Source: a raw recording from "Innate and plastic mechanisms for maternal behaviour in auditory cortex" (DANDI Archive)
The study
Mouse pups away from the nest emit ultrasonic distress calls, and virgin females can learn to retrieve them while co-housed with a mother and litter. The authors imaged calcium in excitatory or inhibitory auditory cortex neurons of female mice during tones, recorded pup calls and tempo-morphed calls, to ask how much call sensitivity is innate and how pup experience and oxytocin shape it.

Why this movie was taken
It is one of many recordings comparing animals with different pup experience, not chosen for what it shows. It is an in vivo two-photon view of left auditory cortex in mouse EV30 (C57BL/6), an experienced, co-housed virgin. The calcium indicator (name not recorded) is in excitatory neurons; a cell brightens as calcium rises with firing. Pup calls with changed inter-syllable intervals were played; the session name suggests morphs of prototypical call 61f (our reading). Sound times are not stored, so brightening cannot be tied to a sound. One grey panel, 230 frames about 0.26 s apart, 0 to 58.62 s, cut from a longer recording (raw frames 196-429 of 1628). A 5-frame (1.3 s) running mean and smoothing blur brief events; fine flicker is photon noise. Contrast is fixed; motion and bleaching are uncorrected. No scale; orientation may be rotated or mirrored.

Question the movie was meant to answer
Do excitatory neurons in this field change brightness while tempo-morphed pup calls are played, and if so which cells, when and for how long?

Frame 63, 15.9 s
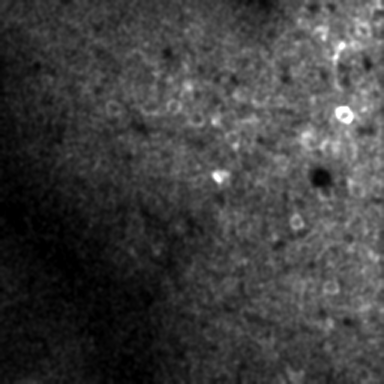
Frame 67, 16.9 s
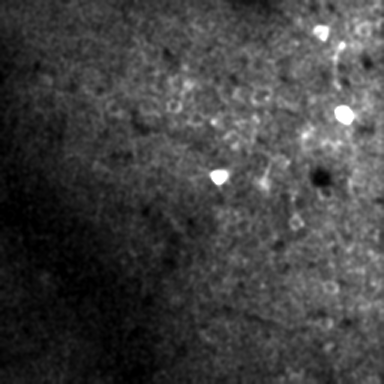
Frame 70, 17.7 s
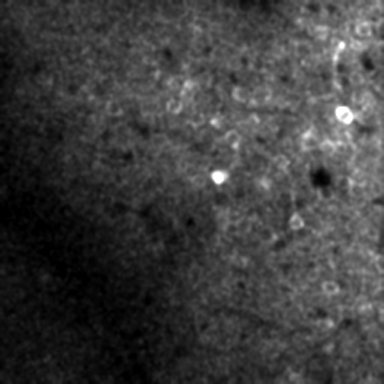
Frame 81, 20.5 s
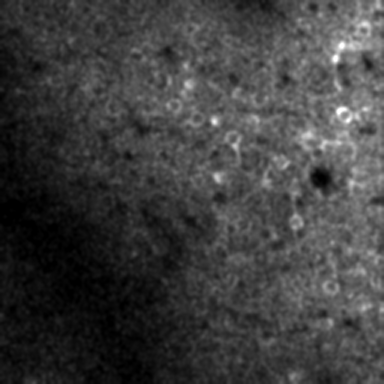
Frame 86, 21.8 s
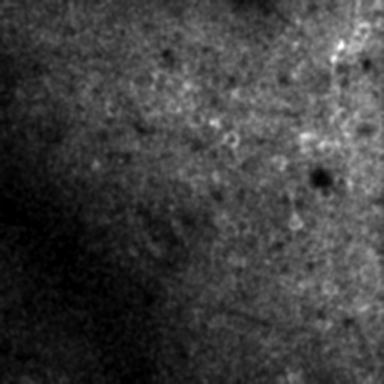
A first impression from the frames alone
A sparse, spatially scattered group of neurons fires jointly in a two-peaked episode lasting about five seconds. Frames: three widely separated somata rise within about half a second, dip together near 18 s, recover by about 19 s and fade by 21.8 s, while their immediate neighbours stay near rest. A small neuron and a weak ring join the first peak only, so recruitment is graded. Neuropil rises by about 5% with the first peak. Known: shared sensory input or recurrent excitation can recruit scattered cortical ensembles. Inference: two successive inputs, or one persistent state with re-excitation, would give the two peaks. Two calls in a morph series are possible, but sound times are missing. Averaging blurs order, and the final loss overlaps a tissue shift.

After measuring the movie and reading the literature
Three scattered neurons fire together in two bursts
In one minute of recording from a mouse's hearing cortex, three well-separated nerve cells lit up within about half a second of each other, dimmed together, lit up again and faded, once only, and without sound times nobody can say whether a pup call caused it.

The cause of this event could not be tested. Sound times are not stored, there is no silent or behavioural control, and the source paper could not be opened. What follows concerns three cells and one event.

What is seen. Three separated somata light up at frames 61-63, peak at 65-67, dip together at 71, peak again at 75-76 and fade by about frame 84. Rises are 22 to 26 robust standard deviations. Rim pixels that never reach white show the same two peaks, so clipping did not make the dip. The image shifts by no more than about 0.3 px over frames 61-82, the vessel stays dark and reference cells show nothing comparable. The rebound is 25-30 units, while the largest rise made jointly by these cells in quiet frames is 5. The running mean blurs order but does not create the second peak. Reading calcium as firing is standard inference.

What is corrected. The right cell was already active alone at frames 48-59. The small neuron joins the first peak but fires alone at other times. The ring does not stand out from its surroundings. Of five cells named, three share both peaks.

What kind of event. With the cells masked, neuropil rises 6.2% with the first peak, the largest such step in the clip, and 0.4% with the second, an ordinary fluctuation. A broad input followed by firing limited to a few cells fits, but a second input too small to see in neuropil fits too. The triplet has no large joint event in two more recordings of the field, and no shared two-peaked group appears in any of five other movies. Two-peaked cells occur elsewhere, and three such cells would share an interval by chance about one time in twenty (p=0.054). The case for common drive therefore rests on joint onset and joint rebound together, and it was chosen after looking.

Was it a call? Neuropil phase agrees weakly across the three EV30 recordings (p about 0.016), but clear 40-frame rhythm is present in only one of them, and not in this one. The first burst is on time for a 20-frame schedule and mid-interval for 40; the second fits neither. Two inputs, one input with re-firing, and spontaneous activity all remain open.

Known work. Synchronous events with and without sound, and sparse ensembles that change from trial to trial, are established in auditory cortex. Nearest is PMC9534770. Only the shared second burst is left, and it was seen once. The deciding test is the stimulus log with the remaining raw frames.

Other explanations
1. Spontaneous or arousal/movement-linked event (0.4). For: mid-interval on a 40-frame schedule; does not recur in three EV30 clips; right cell active 3 s earlier. Against: nothing decisive; untested.
2. One call, then re-firing (0.3). For: onset fits a 20-frame schedule. Against: no 20- or 40-frame autocorrelation in the main movie (0.03, -0.00).
3. Two calls or widely spaced syllables of one slow morph (0.2). For: the session name holds numbers (1150, 850, 1300, 1600, 595) that might be intervals in ms. Against: the second peak fits neither period and has no field-wide step. Their meaning is unknown.
4. Coincidence (about 0.07). For: the event was picked after looking; if three cells are already two-peaked, sharing the interval within a frame has p=0.054, so the matching interval alone is weak evidence. Against: 3 of 4 large onsets within 3 frames, p=0.0013, post hoc; two-peaked events are a minority elsewhere, 26 of 204.
5. Focus, motion or display artefact (0.03). Against: checks.
Mechanism within 1-3: a fixed assembly with re-excitation is not supported. Outside the event only L-U (0.46 main, 0.30 in 533) and R-U (0.31 in 533) of nine pair values pass the random-pair 95th percentile (0.25-0.27), and 1 of 9 passes the 99th.

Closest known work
Nearest: PMC9534770 (Filipchuk 2022, opened at passages): awake mouse auditory cortex, GCaMP6s; synchronous population events averaging 327 ms, in silence (0.42 Hz) and during sounds (about half of presentations). Same: cells firing together with and without sound. Differs: brief events, many trials; no paired bursts about 2 s apart in the passages read. Left as new: only the shared second burst, seen once.
PMC12685297 (opened at passages): different sparse ensembles respond at each repeat of a sound. Same: sparse, non-repeating recruitment. Differs: tones and holographic stimulation.
PMC2214813 (opened at passages): sparse, heterogeneous onset, sustained and off firing without spatial clustering. Differs: single units in rat, 100 ms tones.
PMC4978722 (opened at passages): sustained auditory activity of hundreds of ms to seconds. Differs: rat field potentials.
PMC8057817 and PMC13725235 (OFF responses) and PMC8376248 (ensemble stability): listed in searches only.

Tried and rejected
- Clipping, motion and focus as the cause of the dip: rejected.
- Averaging: the 5-frame (1.3 s) mean smears onset order and makes plateaus, but does not turn one burst into two peaks 9 frames apart in three cells; noise rises in quiet frames reach at most 11.7 units, jointly 5.1, against rebounds of 25-30. It could hide a deeper gap or finer order. This is one optical plane, not a projection. The excerpt (234 of 1628 raw frames) cannot create the event, but it and my seeing the event first bear on the 'once only' claim.
- Between-event correlations of 0.55-0.67: an artefact of my wide detrend; with the event removed they are 0.14, 0.02, 0.46.
- One 40-frame sound schedule for all movies: rejected (40-frame autocorrelation 0.50 in 532, 0.23 in 1101, near 0 in the other four).
- Fixed assembly recurring in 532/533: not found.
- Weak ring as a recruit: not above tissue.
- The movie's largest onset cluster (8 in 4 frames, null mean 3.4) is a different event at frames 212-216; neuropil may inflate such counts.

